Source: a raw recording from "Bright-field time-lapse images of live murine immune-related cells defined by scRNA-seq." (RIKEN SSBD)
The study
The depositors filmed single live mouse cells without labels, then isolated each with an automated cell picker and assigned its type by single-cell RNA sequencing. One set covers three cell lines (T cell, leukemia, hematopoietic progenitor), the other primary blood CD4+ T, CD8+ T and B cells. No treatment, stimulus or control is recorded; medium, temperature and substrate are unknown.

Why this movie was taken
It is one of many recordings that pair a cell's bright-field appearance over time with its sequenced type. It was not chosen for a particular event and may be uneventful. This cell was typed as the leukemia line; that the lines were imaged as a mixture is inferred from the file name. Single panel, greyscale transmitted light, one focal plane, Nikon Ti2-E, 20x objective. Brightness is optical contrast and depends on focus, not a reporter. 30 frames, 1 min apart, 0 to 29 min. The 32 x 32 µm crop is enlarged 4x (0.08 µm per pixel as shown), which adds no real detail; contrast is fixed. The crop appears re-centred on the cell in each frame (inferred), so travel cannot be read. No structure is labelled.

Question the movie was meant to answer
What do the cell's outline, size and internal texture look like, and do they change over 29 min?

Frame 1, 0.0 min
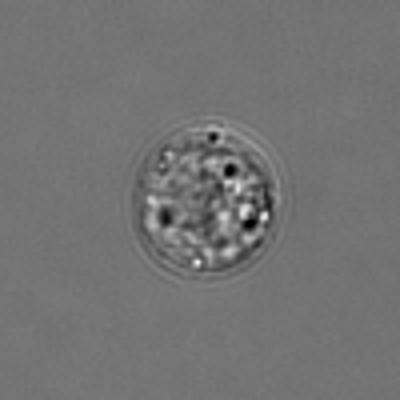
The subject is a single mouse leukemia-line cell, a proliferating blood cell of a kind often grown in suspension, although two other cells of this set typed as the same line crawl with a narrow tail and a spreading front. In cells like this, a thin actomyosin cortex under the plasma membrane holds surface tension, and osmotic pressure pushes back, so a cell with no firm adhesion rounds up. A large nucleus usually fills much of the interior and crowds mitochondria, lysosomes, vesicles and lipid droplets into the remaining cytoplasm. With no label or stimulus, the recording asks how steady this outline, size and granularity are over half an hour of baseline behaviour, for a cell whose identity was later read from its RNA.

At the start the cell is nearly circular in outline, about 11 µm across, with a smooth, continuous edge and no lamellipodium, uropod or large bleb. That suggests even cortical tension and no polarized crawling. Its cytoplasm is coarsely granular: several compact, strongly refracting bodies lie mostly toward the periphery, probably lipid droplets, lysosomes or vacuoles, although focus alone can decide whether such a body looks dark or bright. The smoother central region may overlie the nucleus, but no nuclear envelope is resolved. The intact outline argues against gross lysis, while a single frame cannot establish viability or cell-cycle stage.

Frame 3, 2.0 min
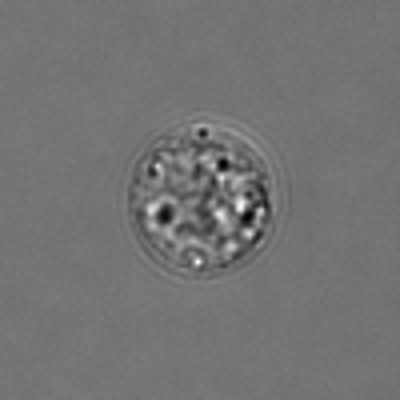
The cell holds its shape while its contents are gently rearranged, as expected if cortical tension and internal pressure stay balanced. Its outline remains round, about 11 µm across, with no bleb or protrusion.

The large refractile bodies can be followed individually and keep their overall arrangement. Relative to the cell's centre they shift by roughly a micrometre or less in most cases, and many drift in the same circular sense. This suggests that the loosely held cell turned a few degrees, carrying its organelles with it, with some independent jostling on top. A few micrometres of steady motor-driven transport would normally take seconds, so these bodies are probably confined by crowded cytoplasm and cytoskeleton, though one-minute sampling would miss brief runs.

The body in the flank opposite the densest granule cluster gains a clearer surrounding halo by 2 min. It probably changed depth as the cell tilted or focus shifted; this does not show that a vacuole swelled.

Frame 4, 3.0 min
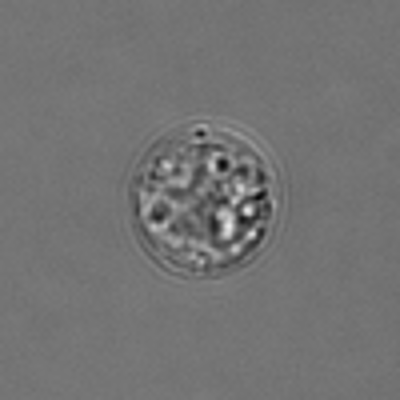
The cell probably rolls partly out of the focal plane this minute, so its contents look rearranged while its cortex holds the edge steady. The texture changes in every part of the cell, far more than in either minute before. In the dense granule cluster the large dark body is no longer recognisable, a bright body now lies near that place, and an elongated bright patch has formed on the cluster's inner side. Elsewhere the bright body at one pole loses about half its contrast, and the large flank body fades and lies at least 0.5 µm farther out.

The two dark bodies nearer the opposite pole stay recognisable and shift only about 0.2-0.4 µm, while the flank body moves in the contrary circular sense. No turn in the focal plane accounts for these unequal shifts. A roll would, because it brings new granules into focus everywhere and moves bodies above and below the axis in opposite directions, yet leaves a round edge looking the same. A focus shift alone fits less well, because the rim and one dark body look almost unchanged. Granules jostling within the cluster may add to it. The elongated patch could be neighbouring granules overlapping, and nothing here establishes fusion.

The outline stays round at about 11 µm, with no bleb or protrusion.

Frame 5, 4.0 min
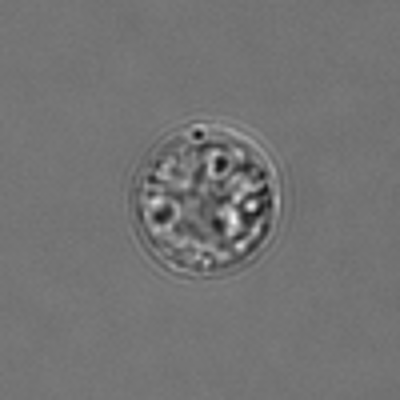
The cell appears to have turned slightly as a whole, carrying its organelles inside an unchanged cortical shell. Relative to the cell's centre, the bodies at opposite poles shift in opposite directions, and the bright body in the granule cluster moves along its flank in the matching circular sense. These shifts are about 0.2-0.4 µm, or roughly 4 degrees, anticlockwise as viewed and in the same sense as the turn over the first two minutes. Probably the loosely held cell was nudged by fluid motion or small changes in surface contact.

The large body in the opposite flank follows less than the rest, so some local jostling or tilt continues. Its dark core and halo have sharpened again, and two other dark bodies gain clearer rims. This shared change fits a small tilt or focus shift better than swelling of the organelles. In the cluster, the bright body and elongated patch both persist, so the new arrangement lasted more than one frame. The outline stays round at about 11 µm.

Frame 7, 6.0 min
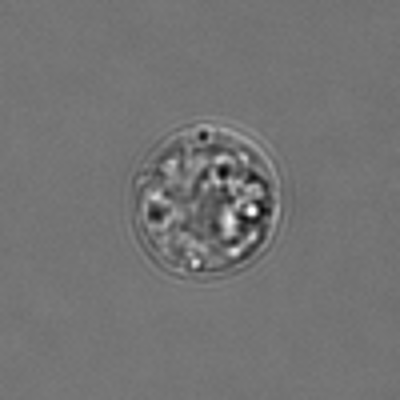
The cell reverses its turn, which shows that it is rocking rather than spinning steadily. Between 4 and 5 min the organelles at both poles, the flank body, the granule cluster and the paired bright bodies below it all swing back together by about 5 degrees, clockwise as viewed and opposite to the turn at 4 min. The slightly uneven rim and its halo swing by a similar angle, so the surface probably turns with its contents. A loosely held cell pushed to and fro by fluid, or pivoting on a small contact, would behave this way.

The next minute is less orderly, with a net turn of only 1-2 degrees. The bright body at the pole opposite the small dark one travels about 1 µm over the two minutes, roughly four times as far as that dark body. The large flank body moves outward by about 0.5 µm and its halo weakens, while the cluster's bright body sharpens at 6 min. These unequal changes suggest that the cell tilted, or that granules changed depth individually, rather than a uniform focus shift.

The outline stays near 11 µm. By 6 min, faint texture lies at the edge beside the large flank body, possibly a peripheral granule or tiny membrane fold, but too weak to call a bleb.

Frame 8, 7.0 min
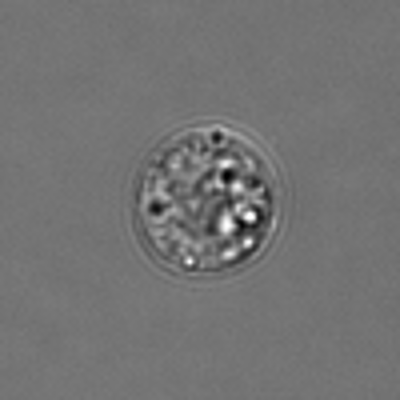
The cell turns further in the clockwise sense it took at 5 min, and its organelles now move together more clearly than before. Relative to its centre, the granule cluster, the large flank body, the bright body at one pole and the paired bright bodies each shift about 0.4-0.5 µm. The whole texture turns by about 7-8 degrees in one minute, the largest step so far, which brings the swing since 4 min to about 14 degrees. The uneven rim shifts in the same sense, so the surface probably turns with the contents. A loosely held cell nudged by fluid or by changing surface contact remains the likeliest cause.

The small dark body at the opposite pole travels about 1.2 µm, more than twice the common shift, so tilt out of the focal plane or its own motion probably adds to the turn. Several cluster granules sharpen and finer texture emerges elsewhere, which fits tilt or a focus change better than new granules.

The outline stays round and near 11 µm. The faint edge texture seen at 6 min is no longer distinct, which argues against a growing bleb there.

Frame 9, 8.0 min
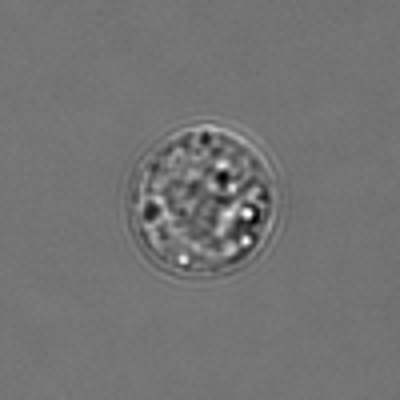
The cell's turn reverses and becomes less uniform, while granules in the cluster redistribute, probably in depth. Relative to its centre, the small dark body at one pole slides back about 0.6 µm, the cluster's bright granule and the large flank body about 0.2-0.3 µm, and one of the paired bright bodies about 0.6 µm, all anticlockwise and against the preceding swing. The bright body at the opposite pole goes about 0.3 µm the other way. A return of about 2-3 degrees fits most of these bodies, with tilt or local movement needed for the rest.

The cluster's compact bright patch becomes dimmer and drawn out, perhaps because overlapping granules moved apart or left focus. The large flank body looks broader and less dark, yet the dark body within the cluster stays sharp. Tilt or individual depth changes therefore fit better than one focus shift. Vacuole swelling would need sustained enlargement to be convincing.

The cortex still holds the outline near 11 µm. A very slight edge peak stays beside the small dark body, perhaps a granule close beneath the membrane, but no bleb grows.

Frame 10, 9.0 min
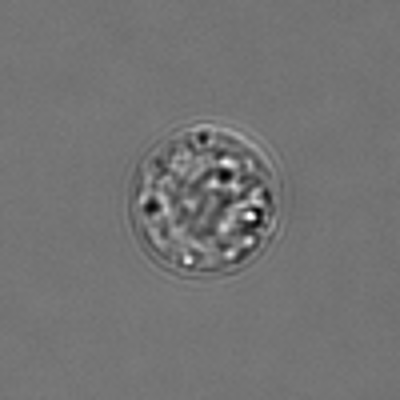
The cell's turn stalls or breaks up this minute, leaving local organelle shifts and probable tilt inside a steady cortex. The two polar bodies move in opposite directions, matching one circular sense, but the large flank body and the cluster's bright granule move in the contrary sense. All shift only about 0.2-0.4 µm, so no in-plane turn accounts for them together, although rolling out of the plane could move bodies at different depths differently.

The large flank body becomes compact and dark again with a clearer rim, reversing its broadening at 8 min. That argues against vacuole swelling and for a change in depth or focus. In the cluster, the drawn-out patch gives way to a smaller bright spot, and a neighbouring granule near the edge sharpens and sits about 0.4 µm farther out. Granules probably moved in depth or separated, without evidence of fusion or secretion.

The outline remains about 11 µm across, and the slight peak near the small dark body has not grown into a bleb.

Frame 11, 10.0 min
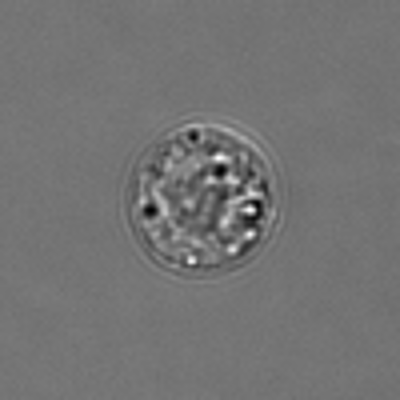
The cell turns again as a nearly coherent unit after the broken-up motion at 9 min. Relative to its centre, the small dark polar body, the large flank body, the bright body at the opposite pole, the paired bright bodies and the cluster's bright granule all shift about 0.35-0.6 µm anticlockwise, or roughly 4-7 degrees. This undoes part of the clockwise swing between 4 and 7 min. Texture near the middle moves little, as expected close to a rotation axis. Passive rocking of a loosely held cell remains likeliest. The slightly uneven rim and its halo turn by a similar 4-6 degrees, so rotation of the contents beneath a stationary surface is unlikely, although peripheral granules contribute to that halo.

The granules keep their arrangement, so they are probably held together by crowded cytoplasm and cytoskeleton. The large flank body stays compact and dark, further weakening the vacuole-swelling idea. The cluster's bright granule looks slightly drawn out inward, perhaps through a small depth change. The cortex still holds a round outline near 11 µm, without a bleb.

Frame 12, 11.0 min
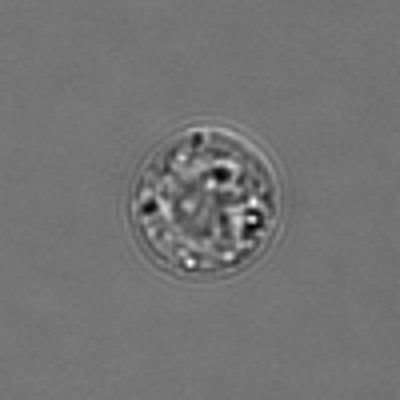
The cell rocks back the other way, this time with more tilt or local granule movement than at 10 min. Relative to its centre, the large flank body and one of the paired bright bodies move about 0.6 µm clockwise, and the cluster's bright granule and the bright body at the opposite pole about 0.4 µm. The small dark polar body barely follows, and the inner dark body moves slightly in the contrary sense. The net turn is roughly 4-7 degrees, too uneven for rigid rotation in the focal plane.

Granules probably also changed depth. The other paired body fades, the polar dark body blurs and lengthens, and compact bright spots sharpen beside the cluster granule, under the inner dark body and near that pole. With some fading as others sharpen, rolling fits better than a uniform focus shift, and new vesicles need not be invoked. The elongated dark bodies may be overlapping granules; one minute's change cannot show fusion. The cortex still holds a smooth, round outline near 11 µm.

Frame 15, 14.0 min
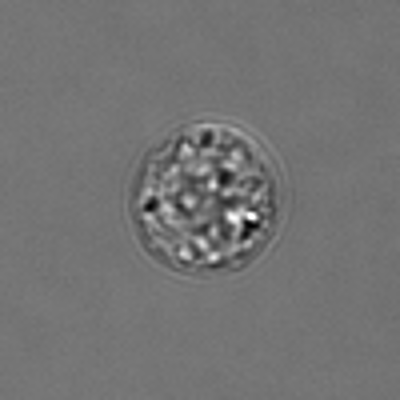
The cell pauses its turn until 12 min and then swings clockwise again, now with signs of tilt or a depth change. By 14 min the small dark polar body and one of the paired bright bodies have each shifted about 1 µm in that sense. The large flank body barely follows and the granule cluster stays nearly put, so this is not rigid in-plane rotation.

The cell's depth relative to focus also seems to jump and return. At 12 min a bright line outlines about two-thirds of the cell's edge, and at 13 min it is gone. The edge measures about 11.4 by 11.8 µm while this line is present. A cortex is unlikely to thicken and thin so completely in two minutes, so a brief lift, settling or focus step is likelier. From 13 min, new bright bodies appear across the previously smooth centre, and the cluster's inner patch brightens beside its granule, again with no need for new vesicles or fusion.

The surface itself may be changing too. Between the small polar body and the flank body, the smooth edge becomes finely uneven at 13 min and stays so at 14 min. Small cortical folds, microvilli or granules just under the membrane could do this, although defocus could mimic it. The cell shows no large bleb.

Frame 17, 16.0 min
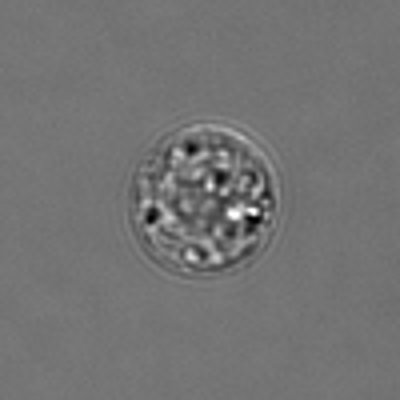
The cell swings back anticlockwise in a nearly coherent turn, carrying its contents in largely the same arrangement. Relative to its centre, the flank body, the cluster's granules, the inner dark body and the bright body at the opposite pole turn roughly 6-10 degrees over two minutes, mostly after 15 min. The small dark polar body goes farther, about 1.2 µm, also moving inward, while the paired bright body lags at about 4 degrees. The uneven rim turns in the same sense, so the surface probably moves with the contents. Passive rocking with some rolling or local movement fits better than rotation in the focal plane alone.

The central bright bodies fade by 16 min, while the polar body tightens and a curved dark rim sharpens near the cluster. This supports a depth change; the rim could be a vesicle's edge or aligned granules.

The surface looks smoother by 16 min, though faint unevenness persists between the polar and flank bodies. Defocus now seems likelier than lasting cortical folding, and the cortex still holds a round cell near 11 µm, without a bleb.

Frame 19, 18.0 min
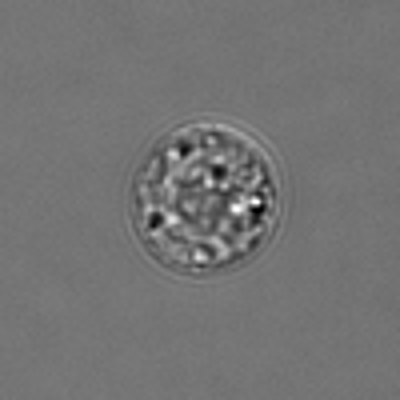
The cell keeps turning anticlockwise, as it has since 14 min, carrying most of its organelles together inside a steady cortex. Over two minutes the small polar body, the inner dark body, the cluster's bright granules, the flank body and the bright body at the opposite pole turn by roughly 7-10 degrees, so the swing since 14 min reaches about 17-18 degrees. The flank body and opposite bright body barely move until 17 min and then catch up. The uneven rim turns with them. Passive turning with some roll or local movement still fits best.

The curved dark rim near the cluster breaks into fine texture by 17 min and does not return, so it was more likely aligned granules or a grazing focal slice than one stable vesicle. The inner dark body fades at 17 min and recovers at 18 min, while a small rimmed bright body becomes distinct near the edge beyond the inner dark body and another brightens beside the flank body. These probably reflect depth changes, as nothing shows vesicles forming.

The edge stays round near 11 µm, without a bleb.

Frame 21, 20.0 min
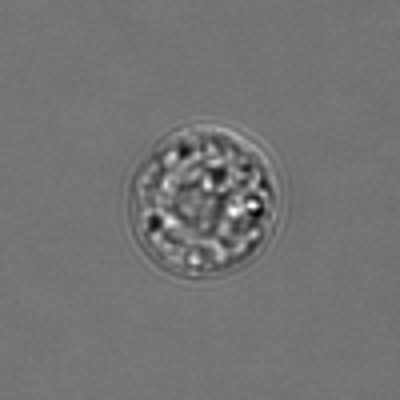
The cell's turning largely pauses, leaving a few granules to shift locally inside a steady cortex. The flank body, small polar body and cluster's bright granule keep nearly the same orientation to one another over both minutes. The bright body near the opposite edge moves about 0.4 µm sideways by 19 min and then partly returns, so its motion is probably local or due to a slight roll. The rimmed bright body near the edge loses its distinct rim by 19 min and then lies about 0.4 µm closer to the inner dark body, more evidence of depth change than of a newly formed vesicle.

Two compact dark bodies sharpen between the inner dark body and the cluster by 20 min, probably entering focus. The smoother centre is now more clearly bordered by granules, as a nucleus displacing organelles outward would produce, although no nuclear envelope is resolved. The outline stays near 11 µm, without a bleb.

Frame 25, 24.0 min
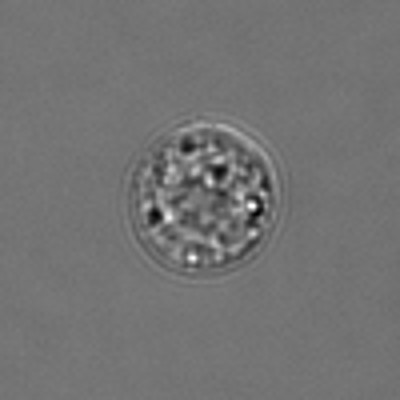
The cell continues its pause until 23 min, then turns slightly, probably with some tilt or roll, while its cortex stays steady. Up to 23 min every tracked body stays within about 0.15 µm of where it was, which shows how still the cell can be. Over the full four minutes the flank body and the cluster's bright granule move about 0.35 µm relative to the outline, the body at the opposite edge about 0.25 µm and the small polar body less. Together they fit a clockwise turn of about 3 degrees, much less than before 18 min.

Most change comes in the last minute. The bright patch beside the cluster granule nearly disappears, the curved bright band bordering the centre breaks up, and the polar body blurs, while the cluster granule stays sharp. This mixture fits granules leaving focus at different depths better than their being consumed or fusing. The centre also becomes more finely textured, so the smooth, granule-bordered zone at 20 min is weaker evidence for a nucleus than it seemed; organelles above or below one could now be in focus.

The outline remains round near 11 µm, without a bleb.

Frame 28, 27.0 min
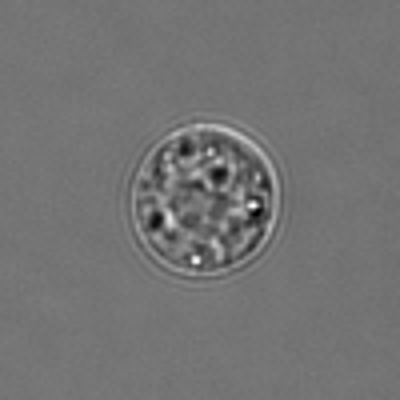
The cell makes only a small, coherent turn, and its focal depth appears to change while the cortex holds its shape. Relative to the outline, the small polar body, flank body, cluster's bright granule and bright body at the opposite edge each shift about 0.2-0.3 µm anticlockwise. That is roughly 2-3 degrees in three minutes, undoing the small clockwise turn of the minutes before, so the quiet phase since 18 min continues.

The clearest change comes between 25 and 26 min, when the weak, uneven rim becomes a bright, nearly continuous ring that is still present at 27 min. A similar but less complete ring appeared for a single frame at 12 min. Fine texture near the flank fades, as does the bright body below the cluster. The cell probably settled, rose or tilted, or the focus drifted, so its widest section now lies nearer focus; a thickened cortex is not needed. The ring measures about 11.3 by 11.8 µm, almost exactly as at 12 min, so the cell has neither swollen nor shrunk detectably in between.

The centre looks smoother again at 27 min, modestly reviving the nuclear interpretation, but no envelope is resolved. No bleb forms.

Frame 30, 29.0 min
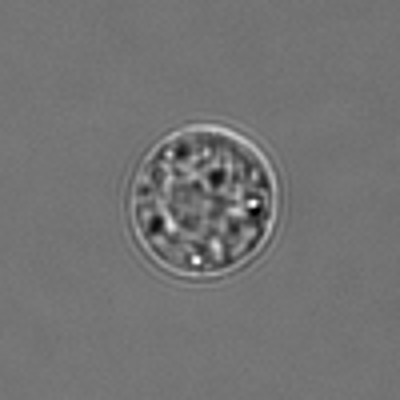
The cell ends the recording much as it began, as a round, unpolarized body whose contents turn slightly and shift in depth. Relative to its outline, the small polar body and the cluster's bright granule move about 0.3 µm in the same circular sense, and the flank body and the bright body at the opposite edge only 0.1-0.2 µm in matching directions. A turn of roughly 2-3 degrees fits, mostly in the last minute, with slight roll or local granule movement.

A bright spot sharpens beside the polar body by 28 min and persists, probably a granule entering focus. By 29 min a bright band again borders one side of the centre, as organelles crowded around a nucleus might, but no envelope is resolved.

The bright rim persists at an unchanged 11.3 by 11.8 µm, which fits a lasting change of focal depth better than a thickened cortex. Over 29 min, outline and size stayed nearly steady, with no large bleb, polarization or division; internal texture changed continually, and much of that probably reflects the cell's rocking and depth changes rather than organelle remodelling.

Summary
Interphase cells that lose adhesion round up as their actomyosin cortex remodels (PMC10165398), and crowded cytoplasm holds their organelles near one another. This leukemia-line cell stayed nearly round and about 11 µm across for 29 min, without sustained polarity, a large bleb or division.

Its main behaviour was rocking. Contents turned to and fro, often as a unit: anticlockwise by a few degrees up to 4 min, clockwise by about 14 degrees to 7 min, back by about 9 degrees (6 by whole-cell texture) to 10 min, clockwise by about 8-11 degrees to 14 min, then anticlockwise by 17-18 degrees to 18 min. In the most coherent minutes the slightly uneven rim turned in the same sense, so the whole cell probably moved, passively. In other minutes, most clearly at 3, 8-9 and 11 min, bodies moved unequally and texture changed widely, as roll would produce. After 18 min turning stayed within about 3 degrees per minute and nearly cancelled. The rim brightened for one frame at 12 min and lastingly from 26 min, probably through altered focal depth.

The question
The movie answers clearly for outline and size and partly for texture. The outline is round and smooth throughout, except for slight unevenness at 13-14 min that was transient and possibly defocus. When the rim is sharply drawn, the cell measures 11.4 by 11.8 µm at 12 min and 11.3 by 11.8 µm from 26 to 29 min. A mean diameter constant within 0.1 µm leaves little room for a lasting volume change beyond about 2-3%, if the shape was also constant in depth. Before 12 min the rim is too weak for that precision. Texture is coarse, with a few large refractile bodies among finer granules. The polar, inner and flank bodies remain recognisable, although the cluster changed at 3 min, while fine texture changes continually. One focal plane cannot separate real reorganisation from roll or focus. One cell cannot typify the line: of three others typed the same, two crawled with a tail and protrusions and one stayed round.

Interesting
1. The cell rocks, then quiets. Reversals are certain, since tracked bodies and whole-cell texture agree; the cause is open. Fluid motion, pivoting on a small contact or weak cortical forces could rock it, and firmer contact could still it after 18 min. Test by imaging the contact zone by interference reflection, on adhesive and non-adhesive surfaces, with tracer beads to report flow.

2. One organelle outruns the rest. Over 29 min the polar body moves about 30 degrees and inward by about 0.7 µm, while the flank body and the bright body at the opposite pole end within a few degrees of where they began. Roll could do this, as could internal transport. The mismatch is fairly certain, the cause is not. Track granules and surface-bound beads in 3D every few seconds; if granules move relative to the beads, perturb actin or microtubules.

3. The rim brightens abruptly twice, briefly at 12 min and persistently from 26 min, at the same diameter. Focus drift or a change in cell height is likeliest, but altered refractive index is possible. Test with quantitative phase z-stacks, using fixed beads as a focus reference.

